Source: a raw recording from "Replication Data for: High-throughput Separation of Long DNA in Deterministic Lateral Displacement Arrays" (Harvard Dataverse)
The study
The authors drive purified, dye-stained DNA by pressure through PDMS micropillar arrays (deterministic lateral displacement, designed to shift objects above a critical size sideways) and vary DNA length, concentration and flow speed. No cells or enzymes; motion is passive.

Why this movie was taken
It is one of many inlet and outlet recordings at different pressures and lambda concentrations, made to compare the lateral positions of long and short DNA. Here phage lambda DNA (48.5 kbp, 3.7 µg/mL) is mixed with a 0.25-10 kbp ladder (100 µg/mL) in 1x TE plus Pluronic, 22 °C; sample enters along one side beside DNA-free buffer. Pressure 50 mbar, mean gap speed about 460 µm/s. Two panels show the same outlet region simultaneously, unregistered: left lambda (YOYO-1), right ladder (YOYO-3); sides, dyes and right-to-left flow are inferred; bleed-through is uncorrected. Pillars are unstained, pitch about 18 µm, gaps 2.8 µm. Widefield 10x, 1.6 µm/pixel. 220 consecutive frames, 51.7 ms apart (exposure 50 ms), 54.28-65.61 s of a 120 s recording; flow start unknown. Flow covers over half a pitch per frame, so DNA is blurred and apparent motion may be aliased. Lightly smoothed, fixed contrast per panel, gamma 0.7; brightness is not comparable between panels.

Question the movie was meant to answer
How are the long and short DNA distributed across the array width at the outlet under these conditions?

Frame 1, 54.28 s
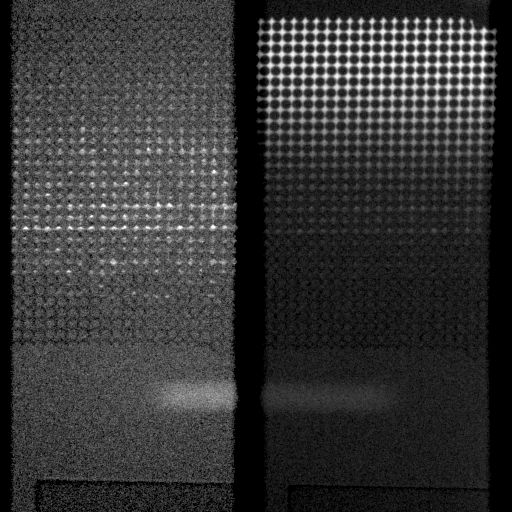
This system is purified DNA carried passively through a micropillar array. Coils of 48.5 kbp lambda DNA (free radius roughly 0.7 µm, known from other work) travel with a far more concentrated ladder of 0.25-10 kbp fragments. In deterministic lateral displacement, small objects zigzag with the streamlines and keep their lateral position on average, while objects above the critical size are bumped by each pillar into the next lane. Long DNA is a soft coil that shear can stretch, so its effective size probably depends on flow and crowding. The recording asks where each population leaves the array.

The two populations already occupy different parts of the outlet. The ladder fills the lanes along one side, presumably the sample side, and fades gradually inward, as expected for undisplaced fragments spreading by diffusion and dispersion. Lambda is sparse there and forms a broad band further in, strongest along a narrow lane about two thirds of the way across, with weaker signal beyond. That suggests most lambda is displaced, but unequally. The weak ladder-channel tail reaching similar lanes may be longer fragments or lambda bleed-through. The far side holds little detectable DNA. One frame cannot separate moving molecules from stuck ones, because bright spots between pillars could be either.

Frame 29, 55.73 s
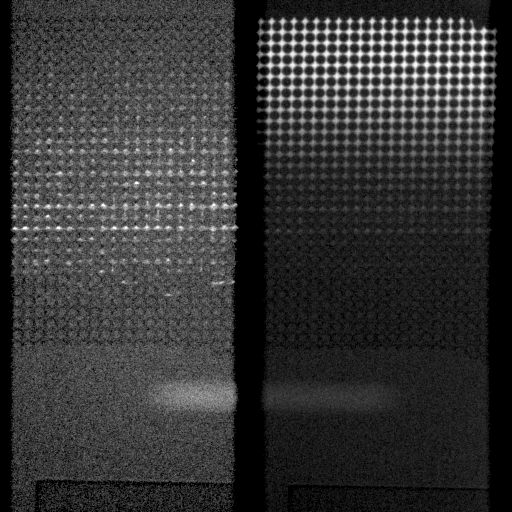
Lambda DNA keeps passing through the outlet while its lateral distribution holds steady. The two strongest lanes, two rows apart, stay bright, but the brightest spots along them change from moment to moment. That favours a changing set of molecules following preferred paths over mainly stuck DNA. A faint streak linking neighbouring lanes stays at one site just inside the strongest lane for about a second or more, so some DNA may be adhered or caught there.

On the far, more displaced side of the band, isolated lambda signals now show the flow directly. Five rows outside the strongest lane, a faint group moves toward the outlet at about 100 µm/s. From 55.4 s a compact streak one row further out covers about a pitch per frame, roughly 340 µm/s, and a brighter object follows it into view five rows out. These are probably rare molecules displaced further than most, perhaps larger coils, concatemers or clumps; blur prevents telling stretching from travel.

The ladder profile does not visibly change. Its many short fragments probably zigzag and average into a smooth, steady distribution, whereas sparse lambda shows number fluctuations.

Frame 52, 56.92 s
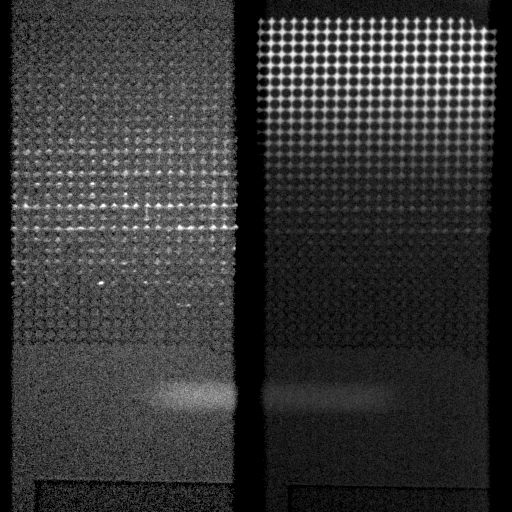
Individual lambda-channel objects travel along the far edge of the band at clearly different speeds, supporting the inferred flow toward the outlet and a changing set of molecules. A faint streak six rows outside the strongest lane crosses the whole view, about 20 pillar pitches, by 56.45 s at a steady 340 µm/s. A brighter object one row nearer the sample side moves at about half that, roughly 165 µm/s, alternating between a streak and a compact spot, and fainter ones behind it in the same row are slower still. Flow between pillars is fastest at the gap centre and mid-depth, so the fast molecule probably rides there while the others travel closer to the walls or touch pillars.

Each object holds its row. With a row shift of 1/50, even a zigzagging molecule changes row only about once per 50 pillars, so row-keeping over this view does not prove bumping. From 56.5 s another rare object enters seven rows out, extending the sparse tail. The main lambda lanes and ladder profile remain steady, so the two populations still leave in different but overlapping distributions.

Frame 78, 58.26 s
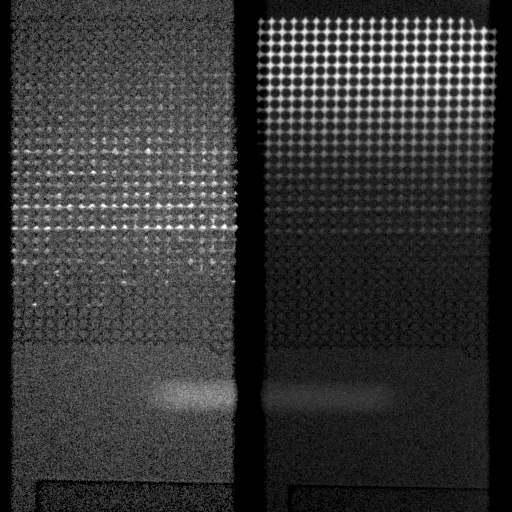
The two outermost bright lambda-channel objects are probably large coils or clumps carried with the liquid. The one five rows outside the strongest lane keeps moving at about 165 µm/s and is carried out of the outlet end by 57.80 s. The other, two rows further out, advances about 13 pitches to 58.26 s, roughly 180 µm/s on average, without a row change. It slows on the way, from about 220 to 155 µm/s, so its path across the gap flow probably shifts or it meets pillars more often. If the pillars are round, liquid moving at 460 µm/s in the gaps would average only about 160 µm/s over a full pitch, because it slows in the wide spaces. These speeds therefore need no catching.

That acceleration and slowing probably also explains the switch between streak and spot, without requiring coil stretching. Fainter signals in the same two rows trail behind, some at only about 90 µm/s, so part of the sparse DNA moves well below the liquid's average.

The lambda band keeps its two strongest lanes while the spots within it change, and the ladder profile holds, so the overlapping separation is steady over these seconds.

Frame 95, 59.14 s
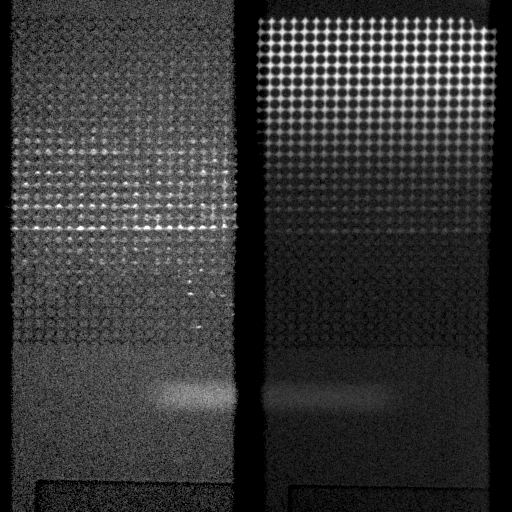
A small burst of strongly displaced DNA is now crossing the outlet, mostly in lanes beyond the steady lambda band. One bright object enters about six rows outside the strongest lane, and another about nine rows outside, close to the far edge of the array. By 59.14 s each has advanced three to four pitches without a visible row change, at about 165 and 180 µm/s, close to the liquid's estimated average. They arrive already far out, so their displacement happened upstream.

Their brightness suggests unusually large coils, concatemers or clumps that are bumped more consistently than ordinary lambda. Averaged along their paths, the ladder channel carries a faint matching signal of only a few per cent, as expected if it is lambda bleed-through rather than ladder DNA. A much fainter object ahead of the bright one, nine rows out, creeps at only about 65 µm/s, and another companion enters seven rows out. They hint at a shared source, perhaps a clump that broke up upstream.

The previous outliers leave the view. The inner strong lambda lane dims at the end, probably number fluctuation, while the ladder profile stays unchanged.

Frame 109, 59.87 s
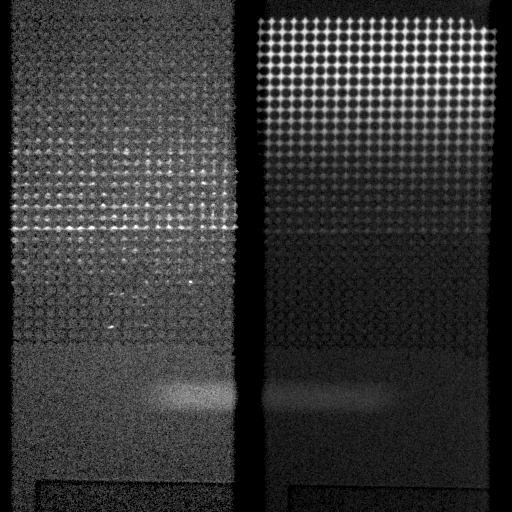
The strongly displaced DNA rides on toward the outlet without visible sideways shifts, so no further separation is apparent over this short stretch. The outermost bright object advances about eight pitches and the one nearer the band about seven, roughly 195 and 170 µm/s, each in its own row. At about 59.3-59.4 s the outermost one passes the faint, slow object in its own row, which is then seen behind it. Molecules sharing a row can thus travel at threefold different speeds, probably because they sit differently across the gap flow or touch pillars. A newcomer enters five rows outside the strongest lane at roughly 150 µm/s, extending the sparse burst.

The middle object increasingly appears as two or more weaker spots about a pitch apart. Fast passage between slow spaces, adjacent molecules or a stretched coil would look similar; a split is not established.

Inside the main band, a short train of bright lambda signal in an inner lane shifts outlet-ward by about three pitches by 59.40 s and then fades. The row between the two strongest lanes begins to brighten, while the strongest lane and the ladder profile persist.

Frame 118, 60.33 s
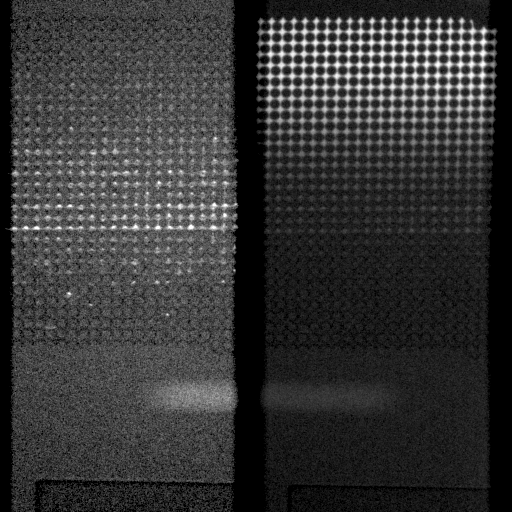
The strongly displaced DNA keeps riding outward in its rows, but its members do not travel at one speed. The outermost object covers about five pitches (roughly 200 µm/s) and nears the outlet end of the view. The middle object advances about four (roughly 170 µm/s), while a fainter spot behind it seems to close the gap until a single brighter compact spot remains at 60.33 s. They may merely overlap in a slow space between pillars, or they may be two parts of a loosely connected clump; joining is not shown. This favours more than one molecule or segment in that group, although transit blur could still explain its earlier doubled look.

A companion one row further out stays separate, at about 185 µm/s. Another faint object, about eight rows outside the strongest lane, moves at only about 90 µm/s, so the sparse tail is still being replenished.

The strongest lambda lane persists as the spots along it change. The row between it and the inner strong lane now carries almost as much lambda as the inner one, so the band is filling in on the side toward the sample. The ladder profile and the overlapping separation hold.

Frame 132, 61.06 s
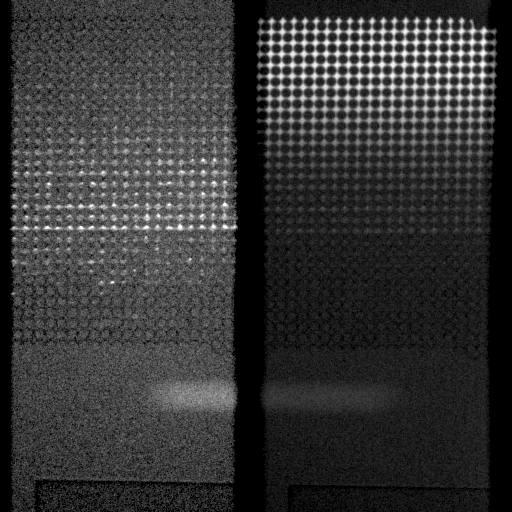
The burst of strongly displaced DNA is draining from the outlet, leaving the outer lanes mostly empty again apart from faint, slow stragglers eight and nine rows outside the strongest lane. The outermost bright object is carried out of view before 60.80 s at about 180 µm/s, and the middle one advances five pitches in its own row (roughly 160 µm/s), reaching the outlet edge by 60.95 s. It stays mostly compact, so any pair seen earlier does not visibly separate again.

Five rows outside the strongest lane, a short train of two or three spots, one pitch apart, moves more slowly at roughly 110 µm/s. It may be several molecules or one large clump imaged across successive spaces. Different speeds could reflect different positions across the gap flow, or pillar contact.

In the inner strong lane, a bright lambda packet advances about five pitches between 60.44 and 60.80 s, then weakens, slows and spreads along the lane, probably by dispersion of neighbouring coils. Its path is continuous from frame to frame, so about 240 µm/s is a real speed, faster than the liquid's average. Lambda keeps building up in the row beside the strongest lane, while that lane and the ladder profile persist.

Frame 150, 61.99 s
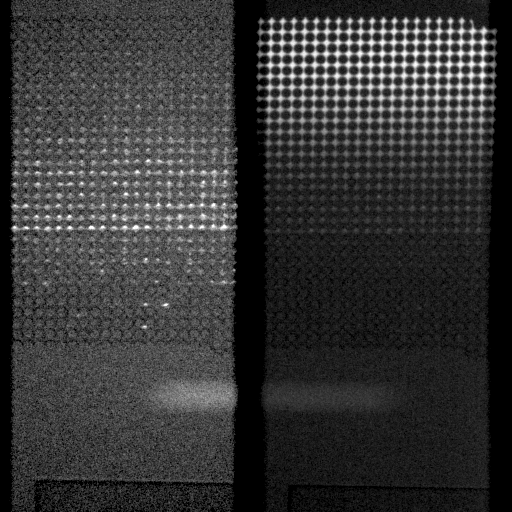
A second small burst of strongly displaced DNA is entering the outlet, so the outer tail is resupplied intermittently rather than ending as the first group drains. From about 61.3 s, a bright lambda-channel object and a fainter partner just downstream travel about seven rows outside the strongest lane, while another object rides about nine rows out. All three advance at roughly 185-210 µm/s without a visible row change. The pair stays about two pitches apart, which suggests shared flow or perhaps a loose connection. These are probably large coils, concatemers or clumps displaced upstream.

The earlier train, five rows out, keeps moving at only about 115 µm/s and dims by 61.99 s, while another streak enters that row. The lasting speed difference fits row-dependent or cross-gap flow, or pillar contact; brief catching would look more irregular.

Ordinary lambda is strongest in its outermost bright lane, but the row just inside it has brightened until it matches the inner strong lane. The lateral profile therefore shifts modestly within the band over a few seconds, probably as the number of arriving coils fluctuates. The ladder profile holds, so the overlapping separation remains.

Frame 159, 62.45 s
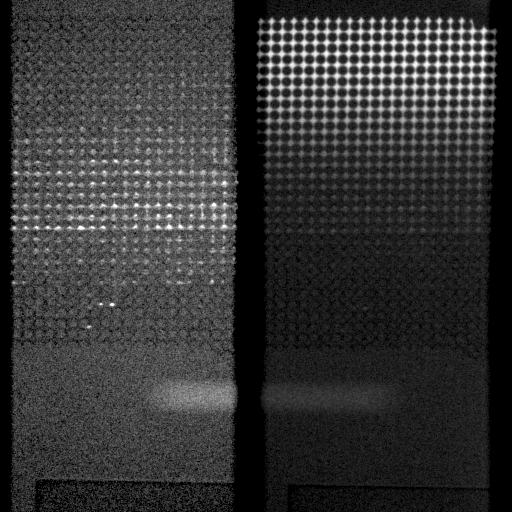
The second burst of strongly displaced DNA rides toward the outlet, but its close pair is not moving as a unit. In the row seven outside the strongest lane, the brighter upstream object advances almost five pitches by 62.45 s (roughly 185 µm/s) while its fainter partner covers about four (150 µm/s), so their spacing falls from two pitches to about one. Shared flow therefore does not hold them at a fixed distance. They are probably separate coils or clumps at different positions across the gap flow, although a flexible tether drawing in is not excluded. The outermost object advances about five pitches (roughly 195 µm/s), and all three keep their rows.

Five rows out, the newer streak moves at roughly 150-170 µm/s, faster than the earlier train there. Row alone therefore cannot explain the slow speed; cross-gap position or pillar contact fits better. More signal follows it in.

The three brightest lambda rows now carry similar signal, and the ladder profile persists.

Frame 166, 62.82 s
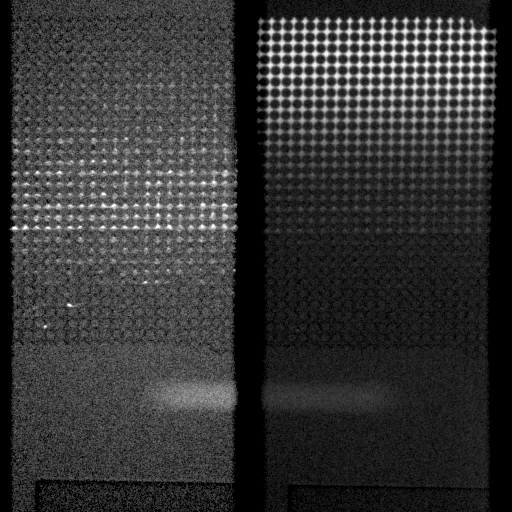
The close pair of strongly displaced DNA has become indistinguishable as two objects. The brighter one, seven rows outside the strongest lane, advances just under four pitches (roughly 190 µm/s). Its fainter downstream partner is still hinted at by 62.56 s, but by 62.66 s only one compact spot remains, followed by an intermittent tail on its upstream side. The faster coil or clump may have overtaken the slower one, leaving it behind as the tail; transit blur or two loosely connected segments could look the same, and joining is not shown. The outermost object keeps a similar speed, and both hold their rows. Five rows out, the fainter signal moves at about 150 µm/s, as before.

Within the main band, a gap in the strongest lambda lane appears to shift outlet-ward by about three pitches, and a short train six rows inside it also moves downstream and weakens. These fluctuations further support a flowing supply of lambda in persistent lanes. The ladder profile is unchanged.

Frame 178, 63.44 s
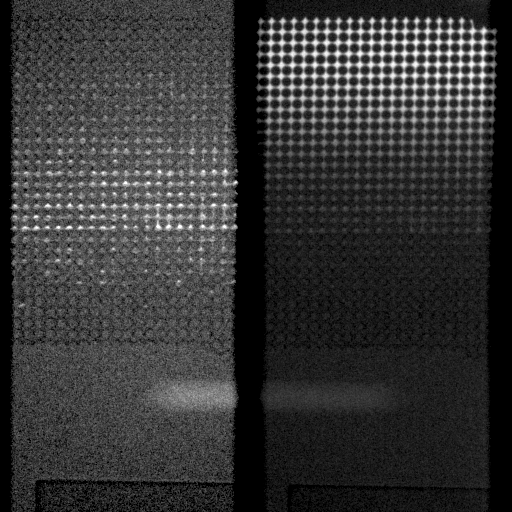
The second burst of strongly displaced DNA leaves the outlet as at least two separate objects, which favours overtaking over pure transit blur. Seven rows outside the strongest lane, the bright coil or clump keeps moving at about 180 µm/s, and from 63.13 s a distinct fainter spot follows one pitch behind. By 63.44 s the bright one has been carried out of view while a faint spot remains in the row. The follower is probably the former downstream partner, though identity across the merge is inferred and a loose tether is still possible. The outermost object has already left by 63.23 s, so the farthest lanes empty again, while sparse signal still comes and goes five rows out.

In the main band, a streak across the flow joins the strongest lambda lane to its inner neighbours at one fixed site, flickering as other signal shifts. DNA adhered to a pillar, or coils lingering in the slow space between pillars, could explain it. The ladder profile and overlapping separation hold.

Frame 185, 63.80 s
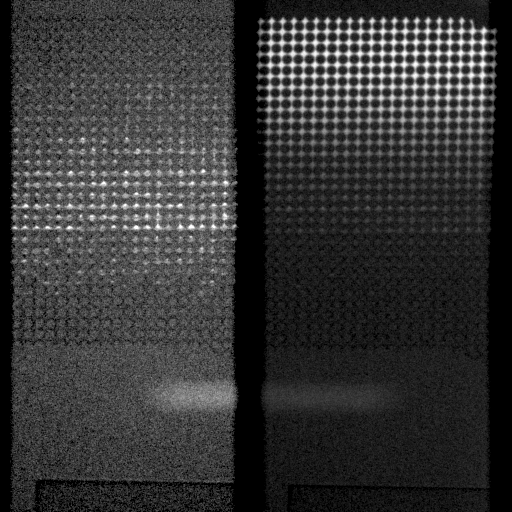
Lambda DNA keeps streaming through persistent lanes while the second burst of strongly displaced DNA finishes draining. The faint follower, seven rows outside the strongest lane, is carried out by 63.59 s, leaving the farthest lanes nearly empty. Five rows out, two isolated signals appear to move only about two pitches each by 63.80 s (roughly 100 µm/s), close to the slow train seen there earlier. Slow passage recurs in this row even though a faster object used it too, so cross-gap position or pillar contact remains the likely reason, with identities uncertain.

In the strongest lane, the downstream edge of a sparse stretch shifts outlet-ward by about three pitches (roughly 150 µm/s), consistent with coils carried at the liquid's average pace. Just upstream, the streak across the flow stays at its site, though weaker, as the spots beside it change. That favours DNA adhered to or snagged on a pillar over chance passage. The ladder profile and overlapping separation hold.

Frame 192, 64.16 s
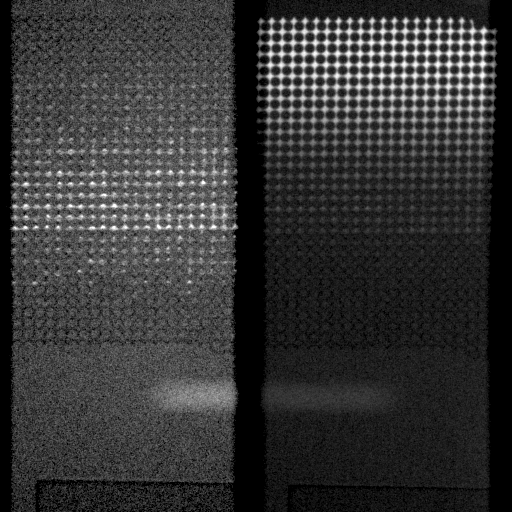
Lambda DNA in the inner strong lane is now moving faster than the liquid's estimated average. The upstream end of a bright stretch retreats outlet-ward by five to six pitches by 64.16 s (roughly 250-300 µm/s), leaving a dimmer stretch behind. One row nearer the sample side, a bright packet advances only about three pitches (roughly 140-170 µm/s). Coils near the gap centre probably ride the fastest liquid, while others stay closer to pillars. An advancing edge is harder to mismatch than single spots, and it agrees with the fast packet that crossed this lane near 60.6 s.

The streak across the flow stays at its site while the bright stretch passes it, which strengthens the case for adhered or snagged DNA. Five rows outside the strongest lane, sparse signal recurs, with a faint neighbour one row further out at the end; any link between them is unproven. The ladder profile and overlapping separation hold.

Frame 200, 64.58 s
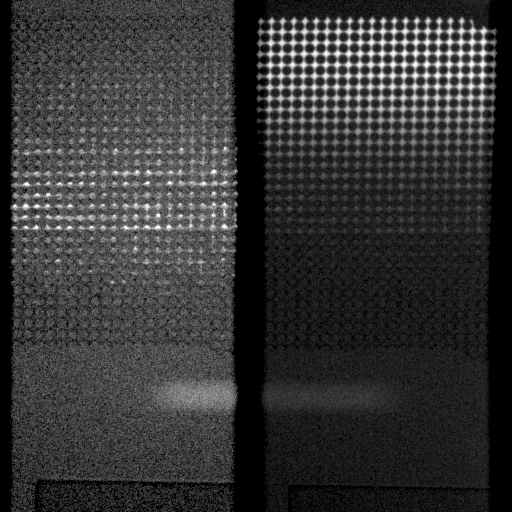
Lambda DNA is still flowing through fixed lanes at different speeds, and the fast inner transport has now shown up in a second lane. Three rows inside the strongest lane, the upstream end of a bright stretch retreats toward the outlet by about five pitches, at steady steps (roughly 220-280 µm/s), until only a short bright segment remains at the outlet end. The strongest lane's pattern shifts more slowly, by about two pitches in 0.2 s (roughly 170 µm/s). Coils in different lanes probably sit at different distances from the pillars, though aliasing could distort either speed.

The streak across the flow stays at its site until about 64.32 s, then fades and is no longer distinct by 64.58 s. That weakens my case for firmly adhered DNA; temporary snagging or coils lingering in a slow space fits better.

Five rows outside the strongest lane, sparse signal recurs, some apparently slow (roughly 100-150 µm/s), with uncertain identities. The ladder profile and the overlapping separation hold.

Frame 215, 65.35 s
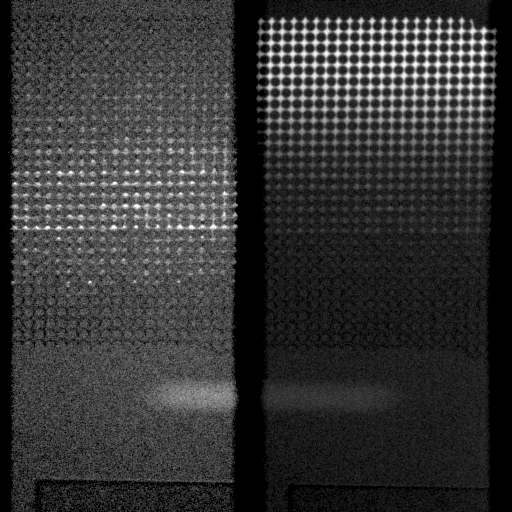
Lambda DNA continues to turn over within fixed lanes, and the bright stretches noted at the outlet end of the inner lanes have now been carried out, leaving dimmer DNA behind. In the strongest lane, the leading edge of a new bright stretch advances about two pitches from 65.09 to 65.35 s (roughly 140 µm/s). A compact packet two rows inside it moves about one pitch in the last 0.1 s (roughly 180 µm/s). Both are close to the liquid's estimated average, so fast transport in the inner lanes is not constant. It probably depends on where coils sit across the gap, although aliasing limits this comparison.

Five rows outside the strongest lane, isolated spots keep arriving, one moving at about 180 µm/s before its identity becomes uncertain. The farthest lanes remain nearly empty. Cross-flow streaks just inside the strongest lane hold fixed sites, mainly toward the upstream end of the view, flickering in strength but lasting about a second. Carried coils would clear such a site in about 0.1 s, so this DNA is probably snagged, adhered or trapped in the slow space between pillars. The ladder profile and the overlapping separation hold.

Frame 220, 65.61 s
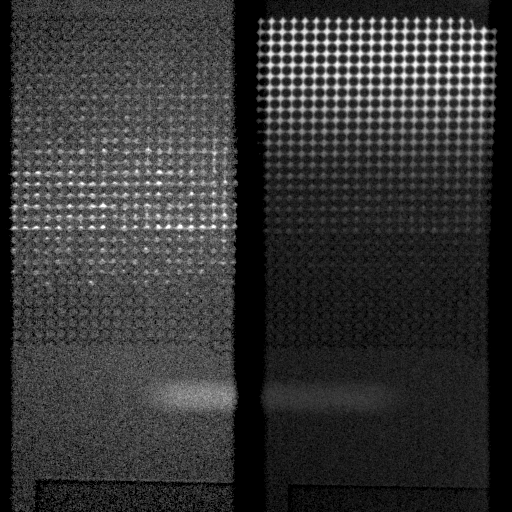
Lambda DNA still turns over within fixed lanes: the compact packet two rows inside the strongest lane advances two to three pitches (roughly 140-200 µm/s), near the liquid's estimated average. In the strongest lane, the bright DNA downstream of a sparse stretch retreats about two pitches while the bright front behind it gains only about one, so the stretch widens, probably because coils there travel at different speeds.

A streak across the flow just inside the strongest lane keeps one site until about 65.56 s, and others near the upstream edge persist throughout, so snagging, adhesion or lingering in slow spaces all remain possible.

Over this recording, most ladder DNA leaves near the sample side and most lambda further across, with overlap and sparse, strongly displaced outliers. The lambda band has filled in on its sample side: the row next to the strongest lane and rows four and five inside it are clearly brighter than at the start, while the ladder profile has stayed constant. Near the strongest lambda lane, the ladder-channel tail brightens and dims together with the lambda signal. Part of that tail is therefore probably bleed-through, or lambda carrying both dyes, rather than longer fragments.

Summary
Pressure carries purified DNA passively through the pillars. Small fragments are expected to zigzag with the streamlines, while sufficiently large coils are bumped sideways; sorting happens upstream, so this view shows the result. The usual empirical formula (PMC10043002) gives a critical diameter near 0.6 µm for these gaps and row shift, well below a free lambda coil. From 54.28 to 65.61 s the ladder profile stays constant: it fills the sample-side lanes and fades inward. Lambda forms a broad band further across, with its strongest lane about two thirds of the way over. Spots and sparse stretches move along these lanes (for example 64.16 and 65.61 s), so a changing set of coils maintains the band. Its outer edge stays put, but from about 58.5 s the row inside the strongest lane, and later rows further in, brighten markedly.

Rare lambda-channel objects travel beyond the band at about 60-340 µm/s without visible row changes. The bright ones mostly move at 160-200 µm/s, arriving singly from 55.4 s and in groups from about 56.5 to 59, 58.7 to 61.0 and 61.3 to 63.6 s. They are probably large coils, concatemers or clumps. Streaks across the flow hold fixed sites for up to one or two seconds, which suggests snagging, adhesion or trapping in slow spaces.

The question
Ladder DNA leaves mostly (about 80% of its lane signal) in the first third of the array width on the sample side, then tails off to about two thirds. Lambda is weak in that first third, occupies about one third to four fifths, and drops sharply beyond its strongest lane near two thirds; only rare objects reach further. Long DNA is therefore displaced relative to short DNA, but the two overlap. All the frames shown above agree; 59.14 and 61.99 s best show the outliers.

The answer is partial. Near lambda's outer edge, perhaps a third to a half of the ladder-channel tail fluctuates with lambda and is probably bleed-through. Unregistered panels and incomparable brightness prevent measuring purity. In a recording of the same mixture at 200 mbar, lambda's edge lies just under halfway across, so displacement appears smaller at faster flow. Without inlet recordings its cause remains untested.

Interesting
1. Lambda ends in a persistent bright lane with a sharp outer drop. Ordinary coils may share a maximum displacement, or a local array feature may collect them. I am confident of the edge, unsure of the cause. Single-dye controls would settle bleed-through, and imaging along the array would show where the edge forms.

2. Strongly displaced objects arrive in loose groups, and some pass others in the same row: a bright one overtakes a faint, slow one at about 59.3-59.4 s, and probably another at about 62.6 s. Clumps breaking up upstream could explain the groups; chance arrival is possible with so few events. Confidence is high for the first overtaking, moderate that they are unusually large, low that they share a source. Higher-magnification imaging, plus comparison of fresh, heated (to separate cohesive-end concatemers) and ligated lambda, would test it.

3. DNA speeds differ fivefold, from about 65 to 340 µm/s, even within one row and sometimes along one path. The fastest probably ride the gap centre and the slowest travel near or touching pillars. Isolated objects followed across the whole view make the differences certain; the cause is a guess. Tracer beads and faster imaging would separate liquid speed from pillar interaction.

